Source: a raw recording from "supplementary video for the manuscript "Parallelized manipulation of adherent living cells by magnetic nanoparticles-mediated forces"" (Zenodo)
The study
The authors load cells with magnetic nanoparticles by endocytosis, plate them on an array of micromagnets and test whether the magnetic forces influence the cells. Particles are rhodamine-labelled, poly(acrylic acid)-coated maghemite (8 nm cores; 2 mM for 18-24 h). Magnetised pillars give gradients of 1,000-10,000 T/m within tens of µm of two opposite edges.

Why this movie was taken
It is one of two example fields of primary mouse embryonic (E15-16) cortical neurons; other videos show other cell types. Neurons are on PDMS coated with poly-D-lysine/laminin, at 37 °C in 5% CO2. Grey is transmitted light; red is nanoparticle rhodamine. The black block at the top is the lower part of one opaque nickel-iron pillar, 100 µm wide; its bottom edge is a magnetic pole. A 100 mT field along the vertical axis is on throughout. There are 199 frames, 10 min apart, from 23 h to 56 h of a 72 h experiment, so the start is not shown. Scale is about 0.7 µm per pixel. This is a compressed colour overlay with labels cropped or covered; red brightness is uncalibrated, cells over the pillar cannot be seen in transmitted light, and there is no nanoparticle-free control movie.

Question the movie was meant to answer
How, if at all, do the nanoparticle signal, cell bodies and processes change over time in relation to the pillar edge?

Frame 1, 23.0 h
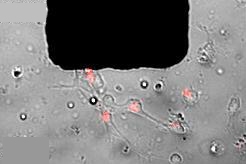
These are embryonic cortical neurons, mostly postmitotic cells that in culture normally settle on laminin, extend several neurites and, over one to three days, make one of them the axon. Growth cones drive this: actin pushes the tip forward, adhesions to laminin give it grip, and microtubules fill the shaft behind and carry motor-driven cargo. Endocytosed nanoparticles normally end up in endosomes and lysosomes, which dynein gathers near the nucleus. The magnetised pole pulls on those loaded organelles, and the experiment asks whether that pull can overcome motors, cytoskeletal crowding and adhesion enough to shift organelles, cell bodies or neurites.

At 23 h several neurons are attached and already bear neurites. Below the pole, a loose group of cell bodies is linked by thin processes, some several soma diameters long and running away from the pillar. Rhodamine sits in compact clusters in the somata, with little visible in neurites, as expected for perinuclear endolysosomes. The cell touching the pole carries signal up to the edge, and an isolated cell to its right has its cluster on the pillar-facing side. Both fit magnetic attraction, but one frame cannot exclude ordinary off-centre organelle packing or chance attachment. Granular and rounded cells nearby are probably unhealthy or dead.

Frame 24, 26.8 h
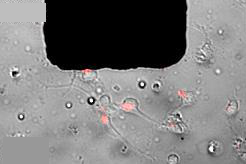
The neurons stay anchored while repositioning their nanoparticle-loaded organelles, and only some of that movement points toward the pole. In the cell touching the pillar, rhodamine that ran well into the soma at 23 h is condensed against the edge by 24.3 h, spreads back into the soma from about 24.7 to 26.0 h, and is pressed against the edge again by 26.7 h, while the cell body below ends up rounder. Magnetic capture of endolysosomes, where the gradient should be steepest, would fit the returns to the edge, but part of the cell could be hidden over the pillar, and ordinary dynein-driven clustering is possible.

The central neuron argues against a uniform pull: its cluster moves sideways to the base of the neurite facing its neighbours, not toward the pole. Organelles probably gather there beside the nucleus, around the centrosome and Golgi. In the isolated cell the cluster wanders but remains on the left, pillar-facing side, while a process grows from about 24.5 h, away from the pole, and links it to the granular cell. The long neurites persist with little net growth, so adhesion and cytoskeleton hold the network's layout.

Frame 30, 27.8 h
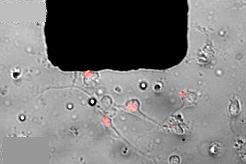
The neurons keep remodelling inside a stable layout, and the largest organelle shift is again not directed at the magnet. In the central neuron, the rhodamine cluster leaves the neurite base on the neighbour-facing side, spreads through the soma at about 27.3 h, and lies near its middle by 27.8 h, a couple of micrometres back, as that side of the soma becomes less tapered. The sideways position was therefore temporary. The organelles probably follow changes in soma shape or in the nucleus and centrosome, with dynein and kinesin moving them.

The process left of the pole-touching cell grows roughly 10 µm, early on running parallel to the edge, then bending away from the pole, which suggests growth-cone steering without magnetic guidance. It carries no visible rhodamine, so little pull is expected there.

The pole-touching cell keeps its cluster at the edge, though it looks rounder and less flattened, and the isolated cell keeps its on the pillar-facing side. Both still allow magnetic retention, but no soma clearly moves closer.

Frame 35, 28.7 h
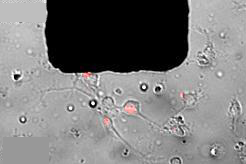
The neurons keep shuttling their nanoparticle-loaded organelles back and forth, and the direction differs between cells. In the central neuron, the cluster slides back to the neighbour-facing neurite base by 28.5 h as the soma tapers there, then broadens across the half of the soma farthest from the pole by 28.7 h. This repeat supports motor transport coupled to soma or nuclear reshaping, and shows the pull is not dominant here.

Nearer the pole, the pole-touching cell's signal spreads into the soma until about 28.3 h, then flattens against the edge. Its organelles keep returning to the edge rather than being fixed there, as expected if attraction biases mobile endolysosomes, although some may lie unseen over the pillar. The isolated cell's cluster also extends inward and returns to its pillar-facing side.

The pole-touching cell's processes toward its neighbours become clearer, while the long leftward process bends its tip away from the pole without net growth. No soma is drawn in.

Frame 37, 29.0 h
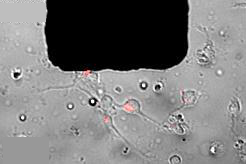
The central neuron sends its loaded organelles back to the neighbour-facing neurite base for a third time. The cluster still spans the half of the soma farthest from the pole at 28.8 h, then packs into the tapered base by 29.0 h, leaving the opposite side clear and rounded. Probably the nucleus and organelles exchange places as motors and actomyosin reshape the soma. The move is again sideways to the pull.

The isolated cell weakens the case for magnetic retention. Its compact cluster moves inward at 28.8 h, then by 29.0 h becomes fainter and scattered along the left and lower margins, including the side away from the pole, as the soma takes a squarer outline. Dispersal along microtubules or cell rotation could explain this, though some dimming may be focus.

The pole-touching cell keeps its cluster at the edge. The long leftward process straightens its bent tip with little net growth, as a growth cone re-exploring would, and no soma approaches the pole.

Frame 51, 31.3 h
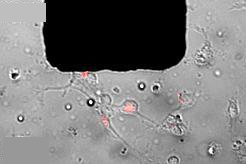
A second neurite near the pole advances its growth cone away from the magnet, while loaded organelles keep cycling inside the somata. This neurite emerges from under the pillar edge, has been there since 23 h, and crosses the long leftward process where that process bends. Its tip shows as a short stub beyond the crossing by about 29.8 h, looks briefly forked at 31.0 h, and by 31.3 h is a thin shoot of roughly 7 µm beyond the crossing, angled away from the pole. A forked, wandering tip is what a growth cone testing two directions on laminin looks like; the two neurites probably only touch or adhere where they cross. The shoot carries no visible rhodamine, so magnetic pull probably did not steer it. The leftward process moves its tip but gains little length.

The isolated cell regathers its cluster on the pillar-facing side by 29.8 h, holds it until 31.0 h, then scatters it again, so the dispersal at 29.0 h was temporary and retention there is at most partial. The pole-touching cell's signal extends into the soma at 30.5 h and returns to the edge. The central neuron's signal again spreads across the half farthest from the pole. No soma advances.

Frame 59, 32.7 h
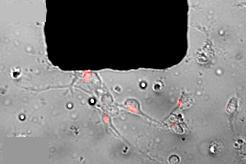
The neurons extend one neurite, let the tip of another waver and gather loaded organelles at process bases, none of it toward the magnet. The long leftward process gains roughly 10 µm in stop-start steps, running parallel to the edge with a wandering tip, as a growth cone probing laminin would. The crossing neurite's tip shortens by about 31.8 h and then flickers between one and two short branches, so its growth cone makes no lasting choice, probably because microtubules fail to hold in either branch.

The pole-touching cell's cluster roughly doubles its reach into the soma by 32.7 h, while a smooth margin extends from the edge toward its neighbours. The cell may be spreading, or sliding out from over the pillar; either way, not all its organelles are pinned.

The central neuron packs its cluster at the base of the process leading away from the pole. The isolated cell's scattered signal regathers where its own process leaves, so its “pillar-facing” position may simply be that of a neurite base.

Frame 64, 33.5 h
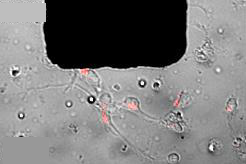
The neurons keep their contacts while organelle shuttling continues, and the isolated cell sends loaded material into a neurite that leads away from the pole. Its process still reaches the granular cell at 33.5 h, but now the proximal part is covered by rhodamine, which lies as a streak along the soma margin and into the process base. This is movement away from the magnet, along a neurite, as expected for motor-driven endolysosomes. The central neuron's process, which ends at the same spot, changes from straight to curved, probably from altered tension.

In the neuron below the cell group, the main cluster stays put while fainter signal spreads about 10 µm toward the clear round soma. That direction is poleward, but the signal flickers and follows the cell axis, so transport between process and nucleus explains it equally well.

The pole-touching cell's signal retreats to the edge, extends again at 33.2 h, then returns: the reach noted at 32.7 h was transient. The central neuron repeats its sideways cycle. The far-right cell's signal becomes clear on its side away from the pole.

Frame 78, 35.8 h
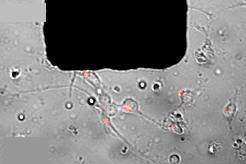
The neurons extend neurites, and one cell makes its first brief excursion toward the magnet while loaded organelles elsewhere still move without a common direction. At 35.0 h only, a compact rhodamine spot appears about 3-4 µm short of the pole, nearly 20 µm from the isolated cell, whose own signal is missing. A faint straight thread joins the spot to the corner of its soma. By 35.2 h spot and thread are gone and signal is back at that corner; by 35.8 h a compact cluster sits there. The thread and return make drifting debris unlikely. Loaded organelles may have been pulled out in a thin membrane tube that recoiled, or carried along a short-lived filopodium.

The long leftward process gains roughly 10 µm, and its shaft runs smoothly back to the cell group. The neurite dropping from the pillar edge crosses it and lengthens by about 5 µm away from the pole. The isolated cell's process to the granular cell persists but fades. The central neuron's process straightens by 34.3 h, probably pulled taut, while its cluster again ends at the neighbour-facing base. The lower neuron loses its poleward spread. The far-right cell becomes bipolar.

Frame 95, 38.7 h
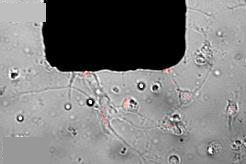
The central neuron rounds up and breaks its process just as a thin thread appears between it and the pole, while the isolated neuron sends loaded material to the pole. By 36.8 h the central soma is compact and refractile, with dark inclusions and rhodamine crowded on the neighbour-facing side. In the single step to 36.8 h a straight thread appears from the pole toward this soma, across a gap of about 17 µm, and stays; faint rhodamine shows at its pole end at 37.0 and 37.3 h only. A little material may have been drawn out on a membrane tether, but the bulk of the load does not follow. The process to the granular cell is broken by about 37.7 h, leaving a curved stump. This fits detachment and probably early death; its cause is not shown. A curved neurite from the cell group reaches the granular cell.

The isolated neuron extends a process of about 20 µm obliquely past the pillar's corner. At 38.3 h a bright rhodamine spot sits on the pole, about 19 µm from its soma, where there was none 10 min earlier. A faint streak then links it to a pointed corner of the soma, whose signal dims. Arrival before any clear process suggests magnetic pull drawing out a tether, though motors in an unresolved filopodium could also do it.

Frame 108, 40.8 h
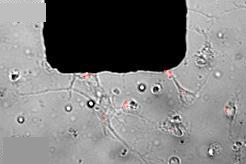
The isolated neuron builds a sturdy process to the pole and shifts more loaded organelles to that end. The faint link of 38.7 h is a distinct shaft by 39.3 h, then thickens while the soma tapers into it. Rhodamine appears at the process base at 39.3-39.7 h; by 40.8 h the soma is dim and a larger cluster fills the pole end, which now holds more than four fifths of this neuron's visible rhodamine. A thread becoming a shaft would fit a tether invaded by microtubules. Kinesin-driven transport, magnetic bias on the organelles, or both could do the moving. The base of the soma stays put, so any pull is drawing out the near side rather than dragging the whole cell.

The rounded central cell, at a similar distance from the pole, keeps its cluster on the neighbour-facing side. Its earlier cycling has stopped, as expected if active transport has failed. Its thread to the pole persists without visible rhodamine, and the bulk of its load does not drift poleward.

Elsewhere, the curved neurite to the granular cell is lost by 39.0 h, and another neurite from the group grows toward it. To the right of the pillar, two neurites touch and part repeatedly, joined at 39.0 and 40.2 h but apart at 39.3 and 40.3 h.

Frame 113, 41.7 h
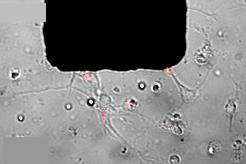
The isolated neuron keeps most of its visible nanoparticle load at the pole end, and what remains behind has moved nearer to it. The end cluster tightens against the edge by about 41.2 h, and a faint rhodamine streak lies in the shaft and its base. The point where the shaft meets the soma is now about 17 µm from the pole rather than 19 µm, and the residual signal, which averaged about 21 µm away at 39.3-40.8 h, lies closer. Loaded organelles are probably in transit, net poleward, by kinesin, magnetic bias or both. The base of the soma stays in place but the body looks flatter, while its opposite process becomes more distinct, as expected if adhesion anchors the cell.

The far-right cell shifts its signal from the pillar-facing side to mid-soma by 41.3 h, against simple magnetic retention. The lower neuron's cluster becomes elongated along its process with little net movement; its fading at 41.2 h, shared by the central cell, is probably focus.

The long leftward process advances roughly 10 µm by 41.2 h, then largely withdraws. The on-off neurite contact right of the pillar is not remade from 41.0 h, so it was not stable.

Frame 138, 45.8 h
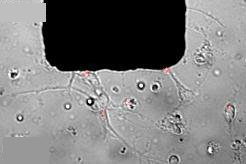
The isolated neuron holds its nanoparticle store at the pole while material keeps reappearing at the fork where its shaft meets the soma, so capture is incomplete. The end cluster flickers in brightness but never leaves the edge, and holds roughly 70-90% of the visible load. Signal lies at the fork, 15-18 µm from the pole, in most frames from 42.3 to 45.5 h and is gone by 45.8 h. The share at the pole falls and rises as the fork brightens and dims, so organelles probably still move both ways, as bidirectional motor transport would allow. The fork itself is about 15 µm from the pole, nearer than at 39 h, while the base of the soma stays anchored.

The pole-touching cell's signal flattens against the edge again. The lower neuron's cluster goes from compact near its neighbour at 43.0 h to stretched along the soma at 44.5 h, then shortens: shuttling without net poleward gain. The far-right cell loses its upper process and gathers signal at that end, reversing its earlier shift. The rounded central cell's main load still does not drift poleward.

A neurite emerging beside the pillar grows about 7 µm away from it, and the granular cell loses its visible signal and refractile body, probably as it disintegrates.

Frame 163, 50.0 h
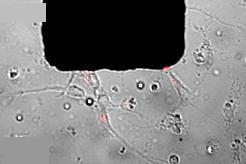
A cell body slides from the group into the long leftward process, the first clear soma movement here. The process base widens at 48.7 h, becomes a spindle by 49.3 h, and by 50.0 h holds a full soma at the crossing neurite, roughly 15 µm away. This resembles somal translocation; in migrating interneurons a lengthening leading process raises membrane tension and triggers actomyosin contraction behind the nucleus [PMC11790904]. The soma carries no visible rhodamine and travels mostly along the edge, so magnetic force is an unlikely cause.

The isolated neuron keeps about 90% of its visible load at the pole, with signal in the shaft at 48.0-48.7 and 50.0 h. Its body is being drawn out: the fork has advanced to about 12 µm from the pole, from 19 µm at 39 h, and the soma between its two arms thins, while the arms' far ends stay anchored. Pull on the pole end or tension in the shaft could do this. At 48.7 h a thin straight thread of about 30 µm appears in one step between its anchored end and the base of the far-right cell.

The pole-touching cell again extends its signal inward. The far-right cell swells, loses its signal by 48.0 h and fragments, probably dying. The neurite emerging beside the pillar grows about 10 µm farther away.

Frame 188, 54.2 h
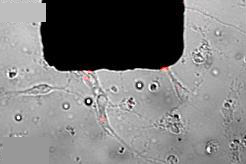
The migrating neuron carries on its somal translocation, leaves the cell group and drags the neurite it crosses. Its body hesitates until 50.7 h, tapers into the leading process, moves fastest between about 52.0 and 52.8 h, and ends roughly 23 µm farther on as a spindle past the pillar's corner, with a thinning process trailing behind. Such bursts usually reflect actomyosin contraction and microtubule-linked pulling on the nucleus. As it passes, the neurite from the pillar edge stays stuck to its rear, bends after it from about 53.3 h and thins, so the two cells adhered and the moving one exerted tension. The soma moves along the edge and shows rhodamine only as a faint trace at 50.3 h, so this mobility is probably intrinsic.

The isolated neuron keeps over 90% of its visible load at the pole. Signal comes and goes in the shaft, then lies at the fork at 54.2 h. The fork holds at about 11 µm from the pole, so the slow drawing-out of the body has stalled while its far ends remain anchored.

The pole-touching cell's signal splits into an edge band and a cluster inside the soma. The lower neuron holds its load on the side of the clear round body away from the pole, so magnetic retention remains confined to material at the edge.

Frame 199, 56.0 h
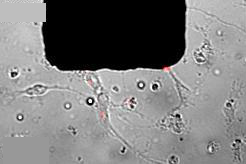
The migrating neuron slows and rounds up, while a sustained store of loaded material stays at the pole only in the isolated neuron. The migrating soma gains about 4 µm along the edge, away from the group, and changes from spindle to oval. Its trailing process stays distinct, and its leading end becomes faint and broad. This fits a pause between nuclear advances, with the growth cone probably re-exploring. The neurite it bent behind it is gone by 54.5 h, so that link broke or withdrew.

The isolated neuron loses the last of its widened fork and by 56.0 h is a thin V of two anchored processes meeting the shaft about 11-12 µm from the pole. Its body has been flattened or drawn out, or partly lies over the pillar. About 95% of its visible rhodamine is at the pole; the rest appears at varying points along the shaft and branches, so some traffic continues.

The pole-touching cell's edge band comes and goes, leaving a much dimmer signal mainly inside the soma. The lower neuron's cluster stretches and recompacts without sustained capture. Magnetic bias on organelles therefore fits what happens at the edge, but no loaded soma was visibly dragged there, and without a nanoparticle-free control neuronal transport could explain the store.

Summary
The cortical neurons hold their layout through adhesion and cytoskeletal support while growth cones extend and withdraw neurites. Their nanoparticles probably sit in endolysosomes moved by motors. From 23 to 36 h, rhodamine clusters shift within somata: the central neuron's goes repeatedly to the neighbour-facing neurite base, sideways to the magnetic pull. That neuron rounds up by 36.8 h, and in the same step a thin, lasting thread appears between it and the pole. It then loses its long process and probably dies.

The isolated neuron changes most. A rhodamine spot on a thin thread nearly reaches the pole at 35.0 h and returns. At 38.3 h a spot appears at the pole within one 10 min step, then a thread and a sturdy shaft follow (38.5-40.8 h). The store persists to 56 h, growing from about three quarters to about 95% of this neuron's visible signal. Meanwhile its fork moves from about 19 to 11 µm from the pole, with its far ends anchored, and its rounded soma is lost. The pole-touching cell's load, often against the edge early, fades and lies mainly inside its soma by 56 h.

From 48.7 h a neuron with almost no visible rhodamine translocates its soma out of the group, bending a neurite it crosses, and pauses by 56 h.

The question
Partly answered. Sustained accumulation at the pole develops in one neuron: compare 38.2 h, with signal at the soma, with 38.3, 41.7 and 56.0 h, with signal at the edge. The abrupt arrival ahead of any clear process, the earlier recoil and the net poleward shift of the remainder favour magnetic pull on loaded organelles, but transport along a fine poleward neurite is not excluded. In the study's other neuron field, two rounded, heavily loaded cells moved to the pole edge within 4.5 h while spread cells with little visible load stayed, which fits attraction opposed by adhesion.

Other cells show no sustained poleward movement. The central neuron's bulk load stays neighbour-facing (29.0, 35.8, 41.7 h), despite its thread and faint signal at the pole at 37.0-37.3 h, and the pole-touching cell's leaves the edge (56.0 h). Neurites grow in several directions, and no loaded soma is visibly dragged to the edge, though the isolated neuron's is drawn out toward it. Visible rhodamine falls several-fold in other cells, so absence of signal is weak evidence. Without nanoparticle-free or field-off controls, magnetic causation is unproven.

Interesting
1. Thin straight threads to the pole appear within 10 min at 35.0, 36.8 and 38.3 h, with rhodamine at or near the pole end, and one becomes a thick shaft. They may be membrane tethers pulled out by loaded organelles and later invaded by microtubules. The threads are clear, the mechanism a guess. Membrane, tubulin and lysosome labels at seconds per frame, with the field switched off after capture, would test it.

2. The neuron leaving the group moves its soma roughly 40 µm between 48.7 and 56.0 h, fastest near 52-53 h. This resembles somal translocation, persisting in a sparse culture. I am confident of the movement, less of its neuronal identity or mechanism. Doublecortin staining and inhibitors of microtubules or myosin II would help.

3. The central neuron's cluster cycles between neurite base and soma as the soma changes shape, then stops after rounding (36.8 h on). Organelles and nucleus may exchange places through motors and actomyosin. The cycling is clear, the mechanism a guess. Nuclear, centrosome and lysosome labels, with dynein or myosin II inhibition, would test it.

